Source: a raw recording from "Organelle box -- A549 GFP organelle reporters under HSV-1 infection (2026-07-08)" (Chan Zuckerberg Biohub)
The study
Live A549 human lung adenocarcinoma cells, each well carrying one GFP-tagged organelle marker, are left uninfected or given mCherry-tagged herpes simplex virus 1 (HSV-1) at MOI 3, and imaged by spinning-disk confocal.

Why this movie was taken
It is one of 32 infected fields (wells B3, C3) filmed with this marker, beside 18 uninfected fields (wells A3, D3), in a collection of organelle reporters under infection; it was not chosen for what it shows. Top left: GFP-TOMM70, mitochondrial outer membrane, a maximum projection that may not span the whole cell depth. Top right: label-free phase, one plane. Bottom left: viral mCherry, which fills infected cells, one plane. Bottom right: Hoechst (DNA), one plane. Seven frames, at 0, 3, 6, 9, 12, 15 and 18 h after virus was added; 0.351 µm per pixel. Fluorescence is shown with fixed contrast and gamma 0.7; the brightest parts can saturate. Bleaching, drift and focus are uncorrected. Cells can move, divide or detach unseen between frames. Fields of one well may overlap and are not independent replicates.

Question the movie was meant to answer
Over 18 h after virus is added, do mitochondria, cell shape, nuclei and the viral mCherry signal change, and if so when and in which cells?

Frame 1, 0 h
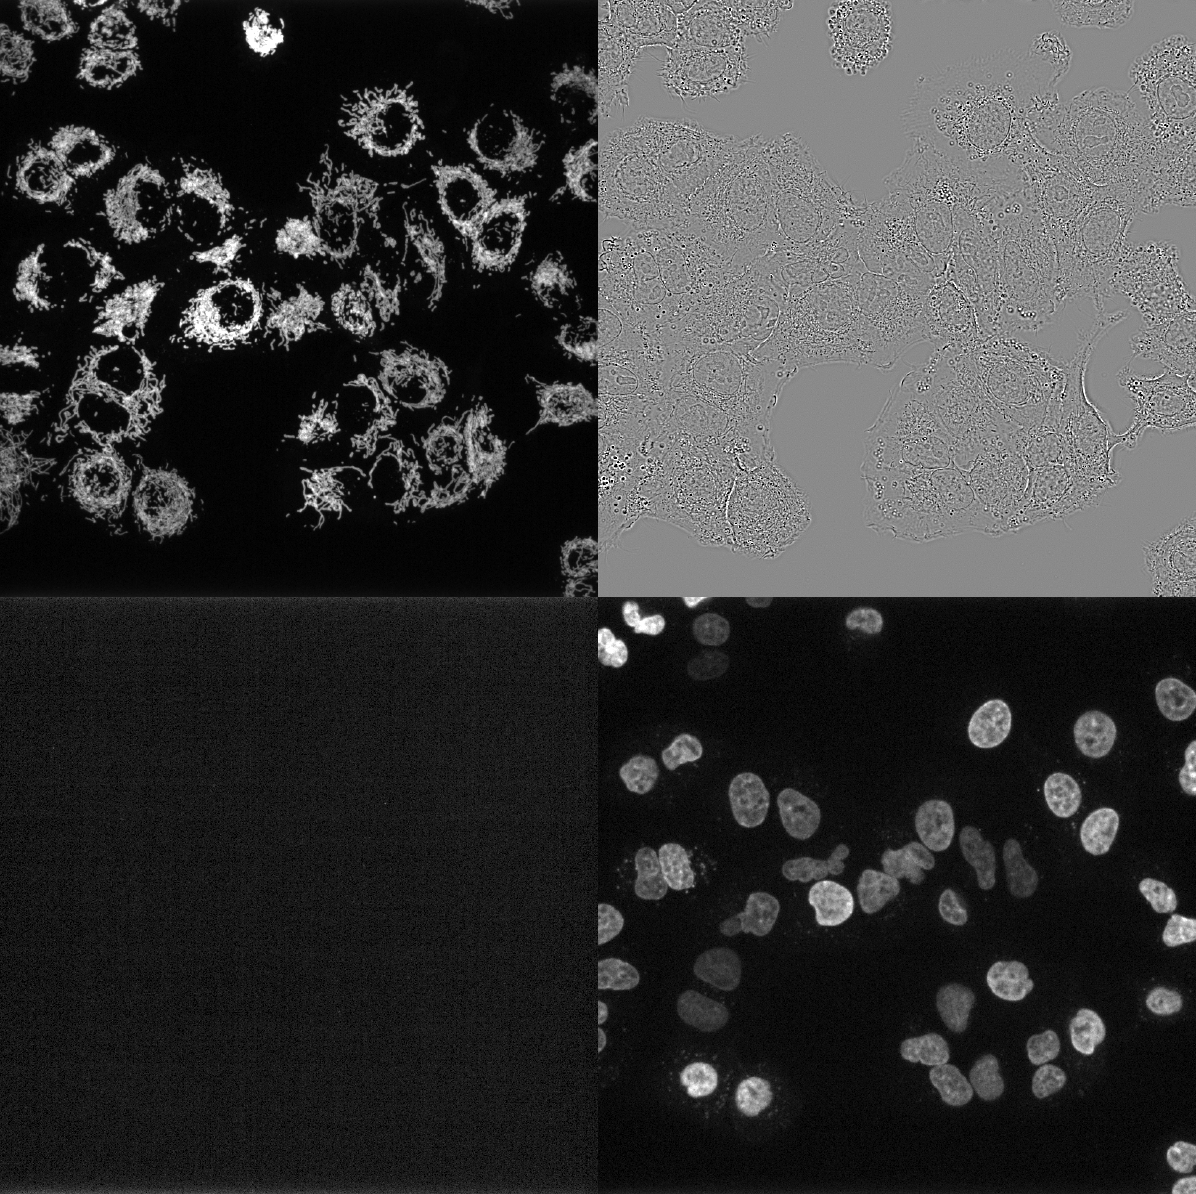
A549 lung epithelial cells grow here as spread, adherent islands, and GFP-TOMM70 outlines their mitochondria. TOMM70 is an outer-membrane import receptor that takes precursor proteins from cytosolic chaperones; the network itself is normally kept in shape by fusion, fission and transport along microtubules. HSV-1 is known to send its capsids along microtubules to the nucleus, where viral genes switch on in sequence and replication compartments push host chromatin aside. The experiment asks whether and when that programme changes mitochondria, nuclei and cell shape. At MOI 3, Poisson statistics predict that about 95% of cells receive at least one infectious particle, but not equally many or in step.

No cell yet makes detectable viral mCherry, as expected before viral gene expression, so this is the baseline. Most cells are flat, with thin lamellae at the island edges, and carry threadlike mitochondria packed around or to one side of the nucleus. Hoechst shows textured chromatin with dark areas, probably nucleoli. Several nuclei are already lobed or elongated, and one compact cell apart from the islands has dense, very bright mitochondria; these variations, like the uneven TOMM70 level between cells, precede any visible infection and should not later be credited to the virus.

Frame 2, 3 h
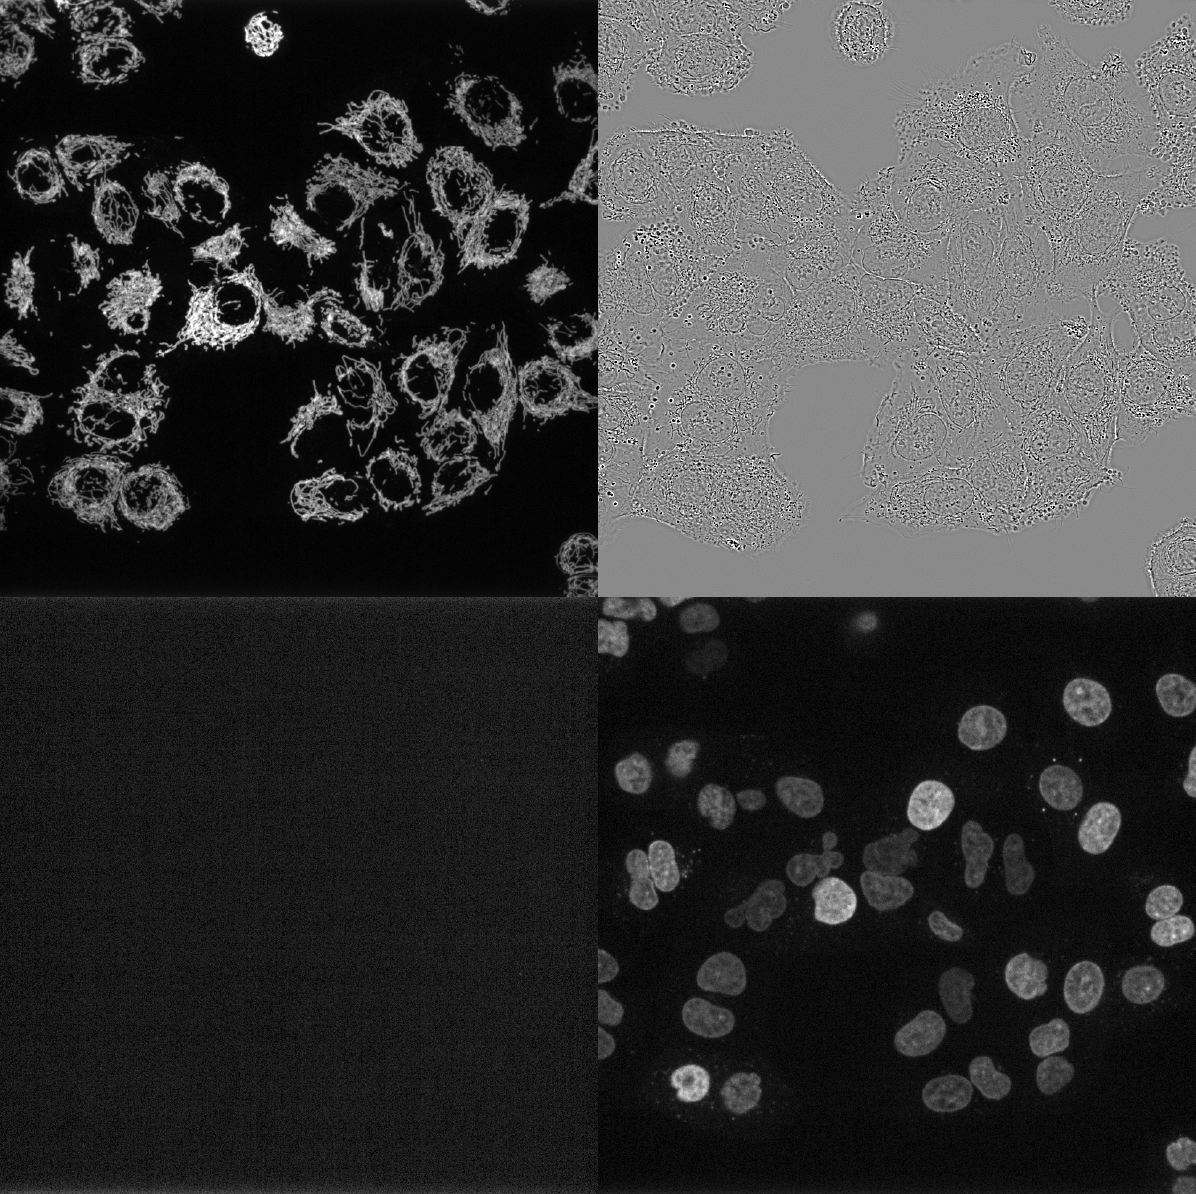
The mitochondrial network has become more threadlike across much of the island while the virus remains undetectable. Many cells now carry long, separate TOMM70-labelled filaments where they had shorter, denser mitochondria at 0 h, most clearly in the lower-right cells and those around the centre; over the field the threads are roughly 15% longer between free ends. Fusion outpacing fission would do this, as would mitochondria being drawn out along microtubules. Two other infected fields lengthen in the same interval, whereas three uninfected fields, imaged on the same schedule, change by only a few per cent. That favours an early response to the virus or its inoculum over handling shared by all wells, though the fields come from few wells and nothing here shows the mechanism.

The cells remain motile and adherent, and neighbours on the right have spread to close most of the gap between them. The isolated compact cell is now rounder, its nucleus out of the Hoechst plane. Elsewhere chromatin stays textured, with no clear sign of replication compartments. Absent mCherry does not exclude entry or early viral transcription.

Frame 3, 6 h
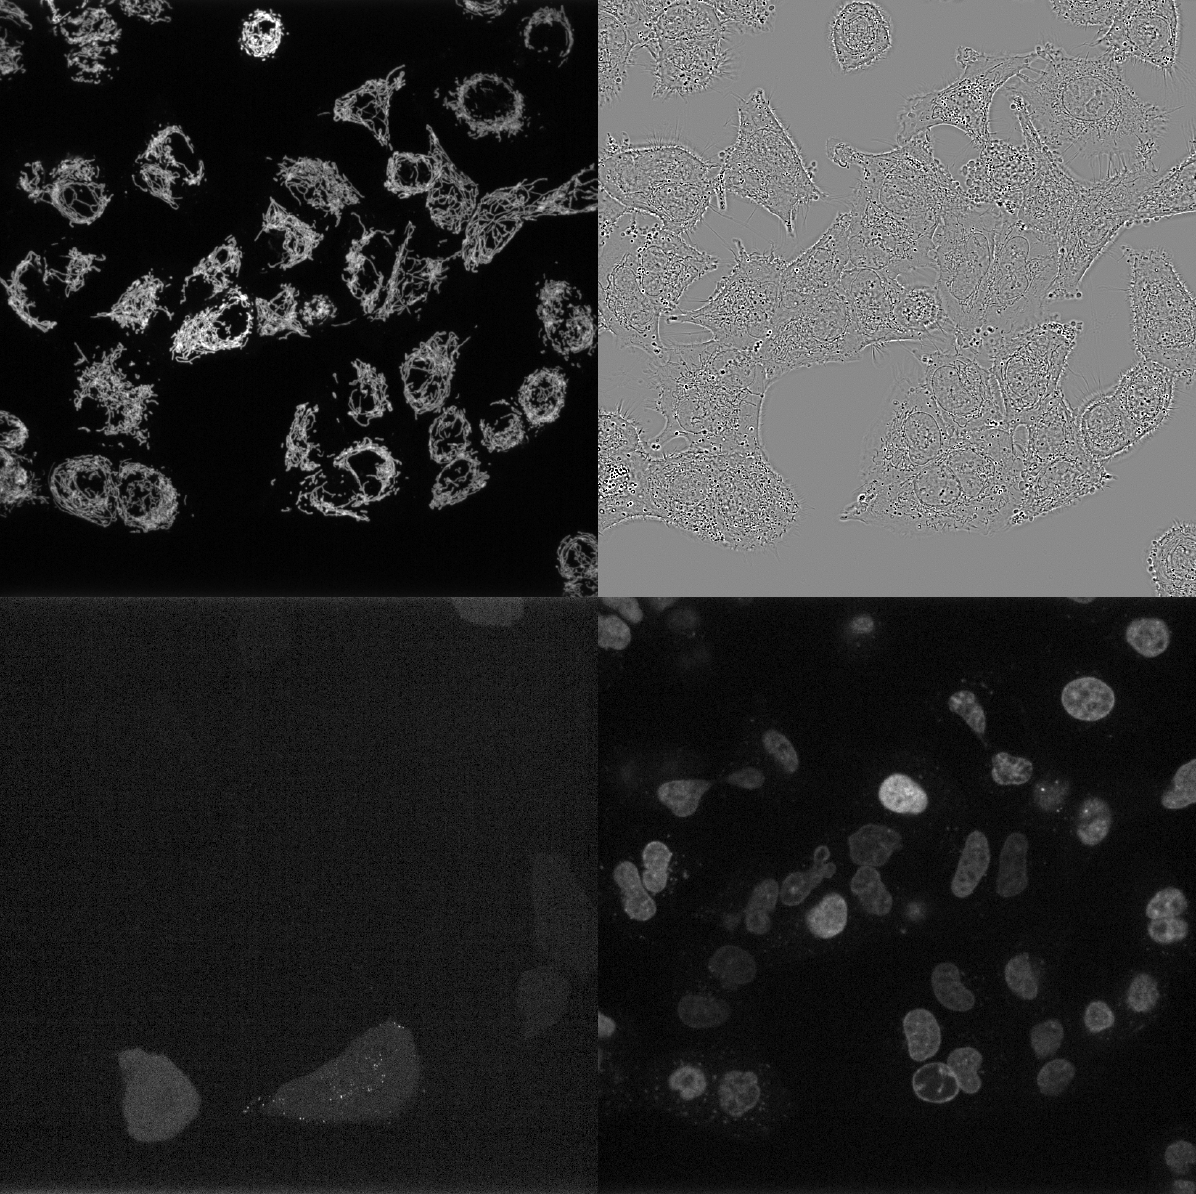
Viral gene expression has crossed the detection threshold in a minority of cells, covering less than a tenth of the island. mCherry fills one cell of the lower-left pair and a cell at the island's lower tip, with fainter signal in a few others along the top and right. This staggered onset probably reflects unequal dose and timing of entry. In the lower-tip cell, the evenly textured nucleus of 3 h now has Hoechst confined to a rim and strands around large dark regions, probably expanding replication compartments displacing host chromatin. Its bright mCherry puncta could be viral protein assemblies or vesicles.

Mitochondria still share the lengthened state, with threads about a fifth longer than at 0 h even in mCherry-negative cells; uninfected fields stay near their starting length. The lower-left infected cell keeps a threadlike network, but the lower-tip cell has some short, separate pieces, so more advanced infection may already differ. Cells that were spreading at 3 h now pull back: several mCherry-negative ones have become angular, opening gaps and leaving retraction fibres. Uninfected islands go on spreading over this interval, so undetected early infection is more likely than ordinary motility. A small central cell has rounded with short, clumped mitochondria and a nucleus out of plane; its cause is unclear.

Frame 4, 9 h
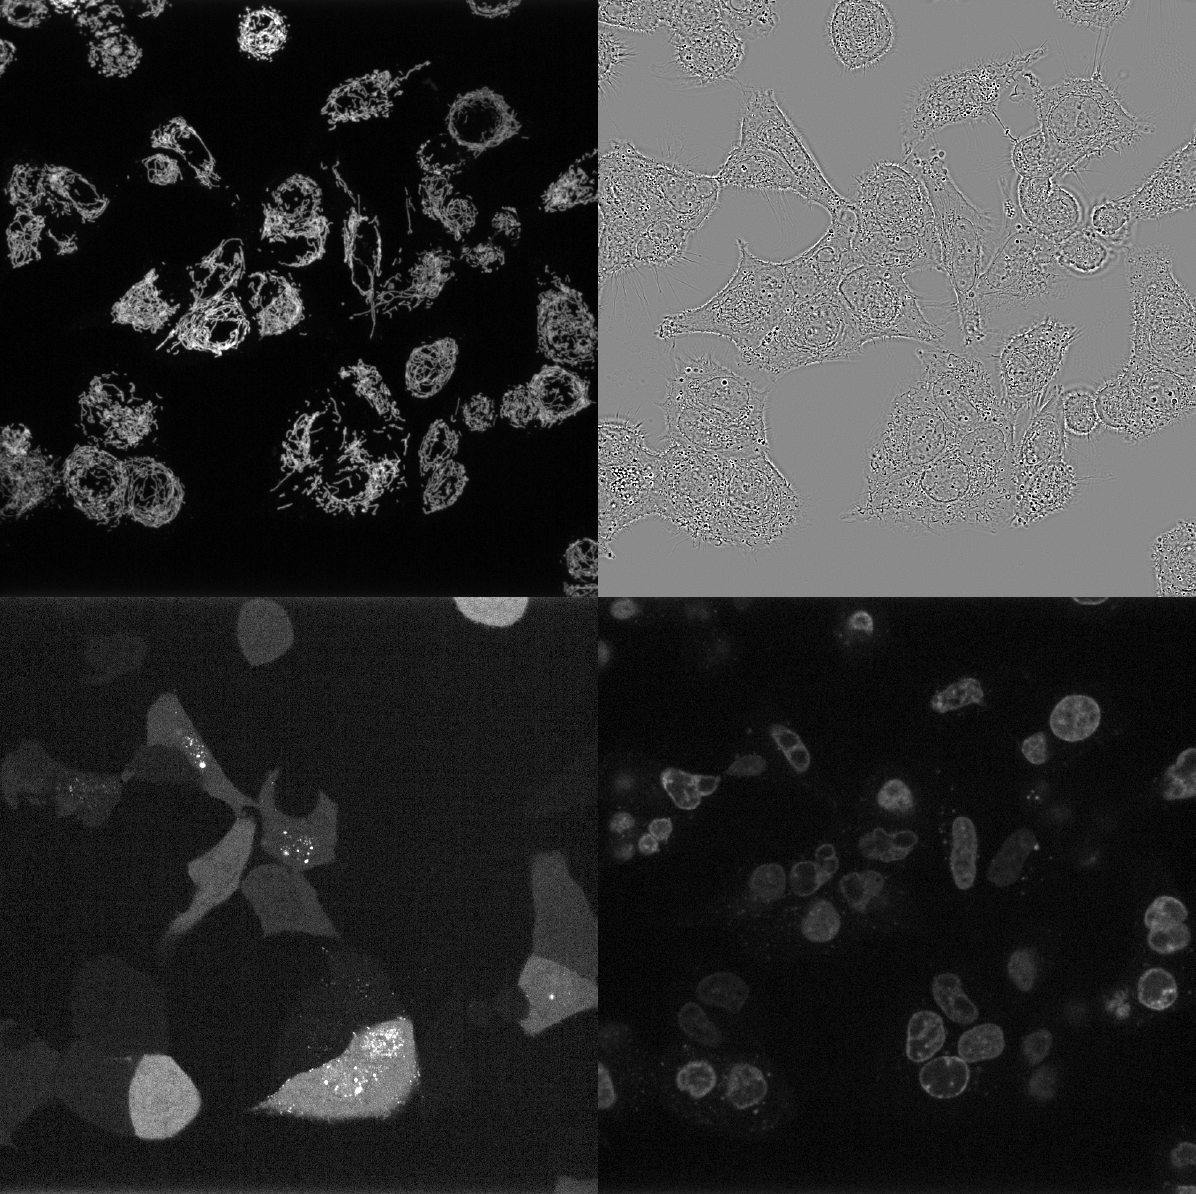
Infection has spread from a minority to much of the island, over a third of its area, while the first expressers have gone on accumulating viral protein. The two bright cells of 6 h are several-fold brighter, and mCherry now fills the central group, the right-hand pair and the isolated compact cell. Most of the new signal is probably delayed expression from the original inoculum, since little progeny would be expected this early. In the upper-left, left-hand and upper central cells, more than four-fifths of the new puncta lie over the nucleus, and those of the lower-tip cell gather into patches over its two nuclei. Nuclear assembly sites would explain this, as would vesicles stacked above or beside the nucleus.

Hoechst has retreated to rims and strands in many more nuclei, including the lower-tip cell's dim neighbours. Replication compartments probably form before mCherry accumulates strongly.

The island also contracts: cells covering about three-quarters of the field at 3 h now cover about three-fifths, whereas uninfected islands keep spreading, so retraction is probably part of the early cytopathic effect. Several right-central cells have rounded without detectable mCherry, their nuclei mostly out of plane; none shows condensed mitotic chromosomes, which makes division less likely. Mitochondria draw closer around the nucleus in some central infected cells but remain threadlike, with no general fragmentation.

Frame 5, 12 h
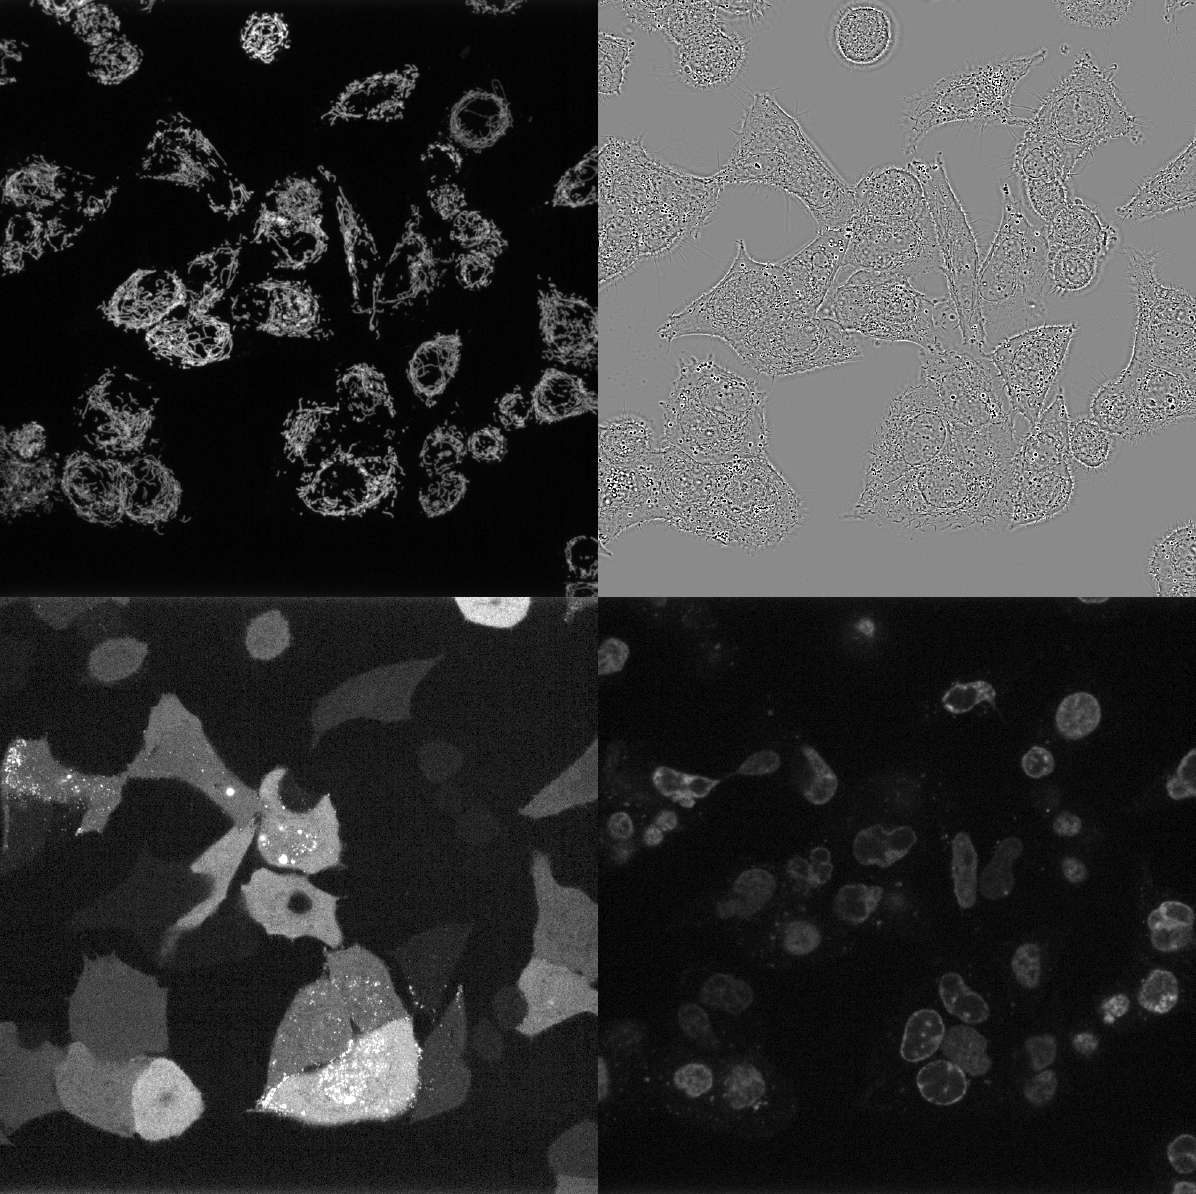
Viral expression is still moving through the island cell by cell. Two neighbours of the lower-tip cell, nearly mCherry-negative at 9 h, now fill with it. One had already shown marginated Hoechst, and its nucleus is now almost an empty rim, supporting replication compartments preceding strong mCherry. Fainter signal reaches several further cells, while the central spindle-shaped cell remains undetectable. Delayed primary infection still fits; spread by early progeny is becoming possible.

The upper-left cell and the dimmer cell beside it, clearly different at 9 h, now carry one even mCherry level with no visible border, and mitochondria bridge the two nuclei. Cell fusion, driven by viral glycoproteins, would do this; expression that merely converged is the alternative. Puncta multiply in the left-hand cell and are no longer concentrated over its nucleus, as if they had spread into the cytoplasm, while the upper-left cell's cluster gives way to one large spot, perhaps by merging, or because the rest left the plane.

Mitochondria in the lower-tip cell, scattered at 9 h, now encircle its enlarged, chromatin-cleared nucleus, probably through altered microtubule organisation or transport; they remain largely threadlike. A tighter ring also forms in an mCherry-negative upper-right cell, so this is not yet specific to infection. The rounded right-central cells have partly flattened, which weakens irreversible cytopathic rounding as their explanation.

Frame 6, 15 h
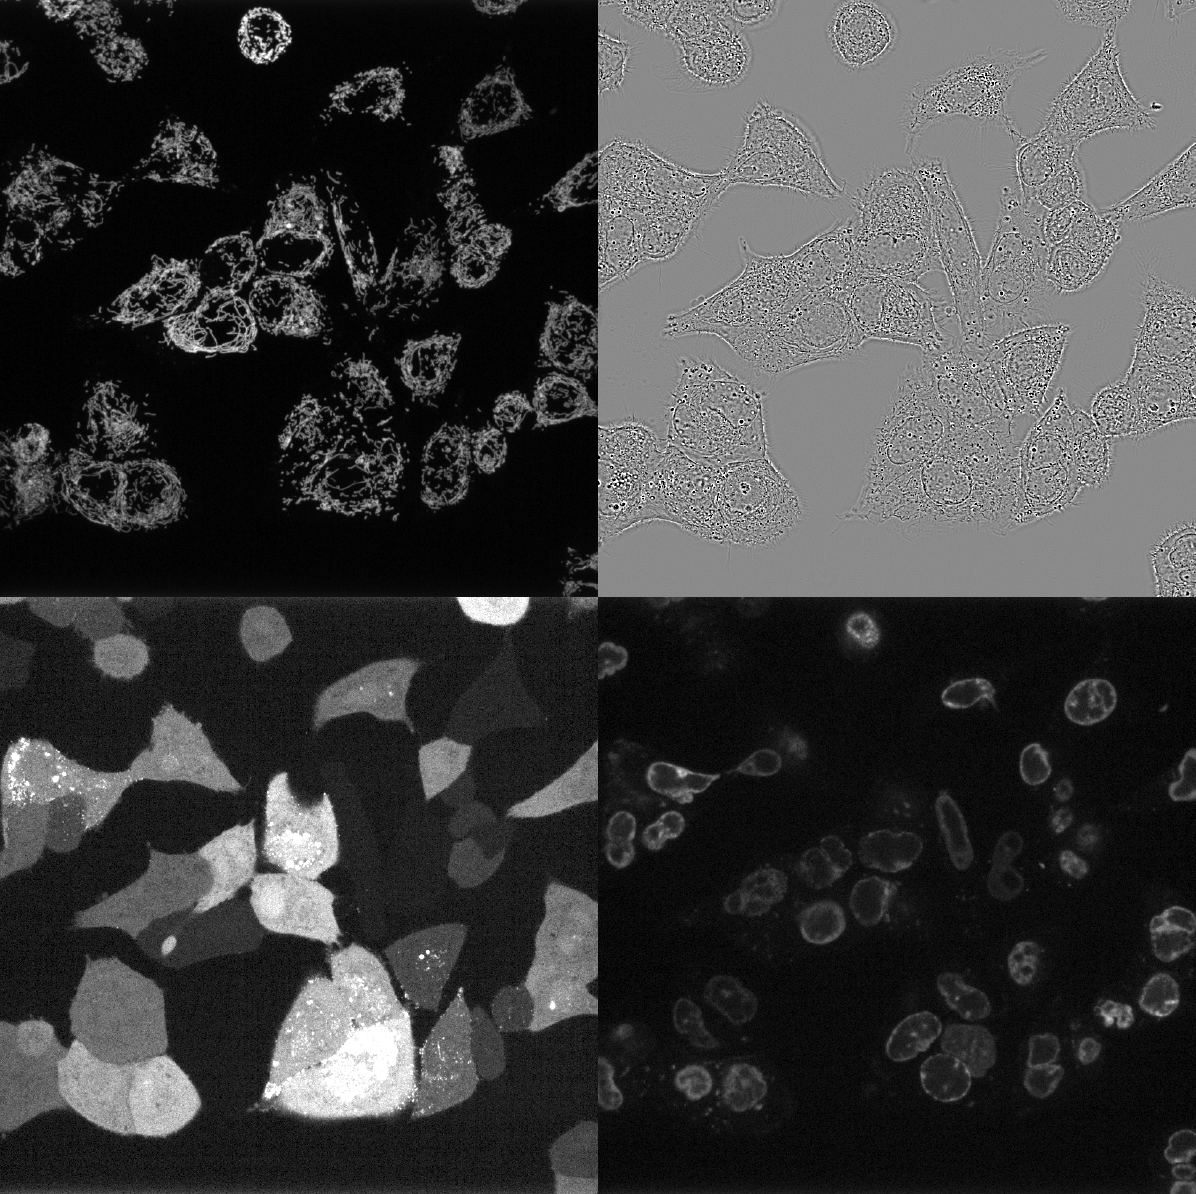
Most of the island, about four-fifths of its area, now shows viral expression, and chromatin displacement again appears ahead of strong mCherry. The upper-right cell, the spindle-shaped cell and a lower-central neighbour are only faintly positive, yet their Hoechst has moved from fairly even texture to a rim, probably as replication compartments expand. The central cells brighten sharply, and in at least two of them, the right-central cell and the brighter neighbour of the left-central cell, mCherry is now roughly 15% stronger over the nucleus than in the cytoplasm, perhaps through nuclear import of the tagged protein. The left-central cell is now positive but still separated from that neighbour by a sharp step in signal. Puncta increase in both cells flanking the lower-tip cell on its right; late primary infection or spread from neighbours could explain this.

Mitochondria diverge between infected cells. Long filaments wrap the enlarged nuclei of the central group, whereas in the lower-tip cell the perinuclear ring has loosened into scattered, shorter pieces, suggesting altered fission or transport. The upper-right cell's ring has also opened as the cell spread into an angular shape, so encirclement is reversible and not a fixed end state. Infected cells remain attached, without general rounding.

